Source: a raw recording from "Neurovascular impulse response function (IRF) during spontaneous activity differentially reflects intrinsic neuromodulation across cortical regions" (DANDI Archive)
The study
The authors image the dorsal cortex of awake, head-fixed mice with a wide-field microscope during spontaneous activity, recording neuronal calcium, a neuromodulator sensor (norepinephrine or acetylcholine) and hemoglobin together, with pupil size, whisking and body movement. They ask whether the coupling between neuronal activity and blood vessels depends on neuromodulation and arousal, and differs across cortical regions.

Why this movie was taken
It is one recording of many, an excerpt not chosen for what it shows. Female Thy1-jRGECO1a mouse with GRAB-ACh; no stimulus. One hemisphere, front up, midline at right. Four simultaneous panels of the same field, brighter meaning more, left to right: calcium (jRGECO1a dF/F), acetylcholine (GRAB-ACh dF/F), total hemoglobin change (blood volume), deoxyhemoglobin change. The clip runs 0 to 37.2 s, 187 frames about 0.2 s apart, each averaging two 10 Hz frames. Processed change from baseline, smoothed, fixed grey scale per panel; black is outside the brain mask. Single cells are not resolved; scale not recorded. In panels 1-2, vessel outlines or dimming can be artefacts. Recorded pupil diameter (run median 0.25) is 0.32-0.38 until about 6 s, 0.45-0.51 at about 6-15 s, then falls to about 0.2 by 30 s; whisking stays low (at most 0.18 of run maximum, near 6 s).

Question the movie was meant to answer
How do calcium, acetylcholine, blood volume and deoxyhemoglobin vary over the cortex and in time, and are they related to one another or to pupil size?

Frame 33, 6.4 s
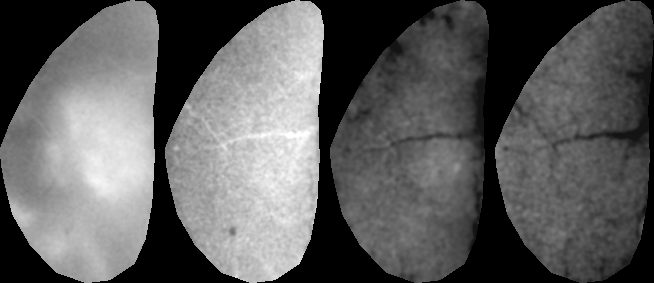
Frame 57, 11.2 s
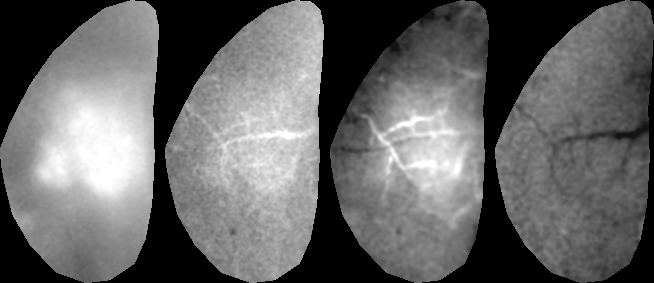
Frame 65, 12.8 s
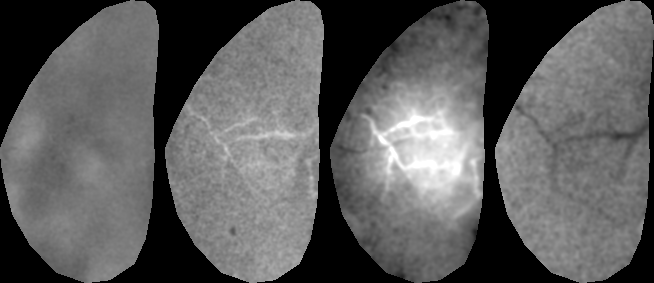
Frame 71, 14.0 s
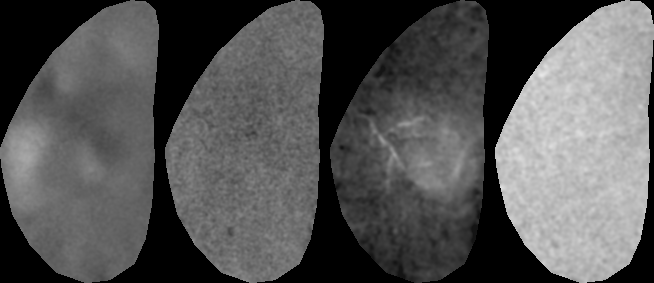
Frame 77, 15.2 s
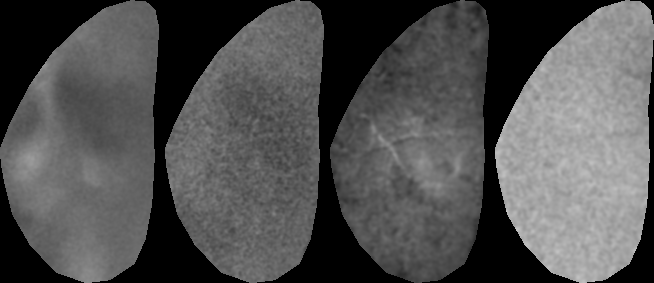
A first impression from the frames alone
Vein branches show which territory was recently supplied, although tissue deoxyhemoglobin looks uniform. Seen in the close-ups: different tributaries become oxygen-rich in different episodes. Several posterior branches draining central and posteromedial cortex appear at 8.4-11.6 s, during the central hyperemia. A straight lateral branch dominates at 20.4-21.2 s, after the lateral calcium bursts and lateral filling. The oblique anterolateral branch and one posterior branch appear at 26.4 s, after sensorimotor and posterolateral calcium at 25.4 s. The lateral-anterolateral side is favoured at 35.0 s. Established: washout is concentrated in draining veins. Inference: the nearly uniform tissue signal hides spatially specific oxygen delivery that can be recovered from branch-specific venous oxygenation. Caveat: the oblique and posterior branches are already dark at 5.2-6.4 s, before the main hyperemia, so branch visibility does not always match local supply.

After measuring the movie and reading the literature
Brain vein branches clear at different moments
In one resting mouse, most of the cortical surface veins traced became oxygen-rich at different moments, roughly following where blood volume had just risen, but the tissue between vessels showed much of the same regional difference once its large shared swing was removed.

When cortex becomes active, more blood arrives than is needed, and the veins leaving it carry blood that is less deoxygenated. The first reader saw branches of a transverse vein darken in different episodes and proposed that they recover oxygen delivery hidden in uniform tissue.

The observation holds in this clip. With flanking tissue subtracted, the posteromedial branch fell by 0.61 uM at 8.2-10 s while the lateral and anterior veins did not change; at 20.2-21.6 s the lateral and anterior veins fell by 0.37 and 0.45 uM and the posteromedial and oblique branches did not. The 35 s difference is small, and all branches fall at 5-6 s. A shared component still carries 71% of vein-pixel variance.

Several results limit the interpretation. The oblique branch did not follow its surroundings in either run. On the strict test, own-catchment blood volume passed for 6 of 8 branches here, 7 of 8 in another run of the same mouse, and 6 of 8 in both; the own catchment was the best match in both runs for only 2 of 8. Lagged calcium passed in both runs for 3 of 8. Among the five other movies, vein pixels matched local blood volume in 3 and lagged calcium in 3, both in 2. The safe unit is a lateral/anterior group against a central group, whose vein contrast follows blood-volume contrast at r = 0.93 and 0.91 in two runs of one mouse.

The 'hidden' step is too strong. One shared swing carries 97% of tissue deoxyhemoglobin variance, which makes tissue look flat. With vessels masked, the remaining tissue contrast is nearly as large as the vein contrast and follows blood volume at 0.87 and 0.85, and the tissue residual follows local blood volume in 6 of 6 movies. Veins nevertheless add information: their partial correlation with blood volume, given tissue, is 0.69 and 0.68. So tissue does not hide the pattern, but veins show it more cleanly.

The best account is ordinary regional venous washout over a global swing (0.75 for two groups). This cause is inferred: flow, drainage fields and saturation were not measured, raw frames for a movement test were not available, and artery or conversion crosstalk may contribute, especially beside bright arteries. Smoothing can blur veins into tissue but cannot make branches diverge.

The source paper could not be read; its abstract does not mention veins. The nearest paper opened, PMC11931294, separates vein types around locomotion. What remains new is modest: branch-level grouping at rest and its comparison with tissue, in one mouse.

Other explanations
1. One shared time course scaled by calibre: rejected as a full account in 2 of 2 runs of this mouse (L-P3 r 0.08 and 0.00). The shared part still dominates (71%). Likelihood as full account 0.03.
2. Movement or focus: not tested with raw frames, because only processed change movies are available. Two-edged patterns occur along the trunk and midline in some movies; L, F and AV change with one sign while posterior branches do not. Trunk centroid varies by about 0.6-2.6 px, more at its lateral end during hyperemia. Likelihood 0.05.
3. Crosstalk from dilating arteries or the two-wavelength conversion: O, P1 and AM lie beside or across bright arteries. L, F and AV do not, but L shows a negative HbT band at 8-12 s, so its HbR there may be affected too. The acetylcholine panel mirrors branches (-0.75 to -0.93) but is itself absorption-affected and corrected. HbT contains HbR, so the two are not independent measures. Likelihood as main cause 0.1, as contributor 0.4.
4. Ring subtraction creates the match: raw vein values give a similar matrix; placebo tissue spots gave mean r 0.16 and 0.10, SD about 0.3.

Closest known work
Nearest opened: PMC11931294 (passages read). Wide-field spectroscopy in awake mice, with artery, whisker vein and draining vein as separate regions, some found by PCA, around locomotion. Same: veins of different territories behave differently. Differs: mainly HbT and an early fall in the draining vein; the passages read do not match tributary HbR to calcium or catchment. Left as new: branch-by-branch HbR grouping during rest, in one mouse, with a direct comparison to tissue HbR.
PMC10592480 (passages read): calcium and hemoglobin in awake Thy1-jRGECO1a mice; regional HbT rise with HbR fall. Averaged regions; vessels appear only as correction artefacts.
PMC11177117 (passages read): a 525/625 nm, jRGECO1a and GRAB-ACh system, probably the kind used here (inference). Gives the HbR estimate and absorption correction; no branch analysis in the passages read.
PMC7214844 (not opened): human cortical vein pulsatility; only loosely related.

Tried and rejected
Unmixed streams inside the trunk: hinted at by the second component, but the centroid shifts are small and inconsistent along the trunk; dropped. Acetylcholine panel as independent confirmation: rejected, absorption-affected. One branch, one territory: rejected on rank (2 of 8 best in both runs). My first draft's statement that the veins add nothing beyond tissue was wrong and is withdrawn: partial correlations favour veins. The first draft's 'only after 14 s are veins cleaner' is also withdrawn: the gap (0.74 against 0.50) shrinks after 20 s (0.69 against 0.65) and is small in the repeat run (0.59 against 0.52).
Could the processing produce it? Pairs of frames averaged (0.2 s) and 1.5 px smoothing cannot create different branch time courses but blur veins into tissue, which vessel masking reduces but does not exclude. Red light spreads in tissue, so tissue HbR may be flattened (inference). The 37 s clip has few independent episodes, so circular-shift p values are weak. Groups were chosen after seeing the main movie; catchments are positional discs.

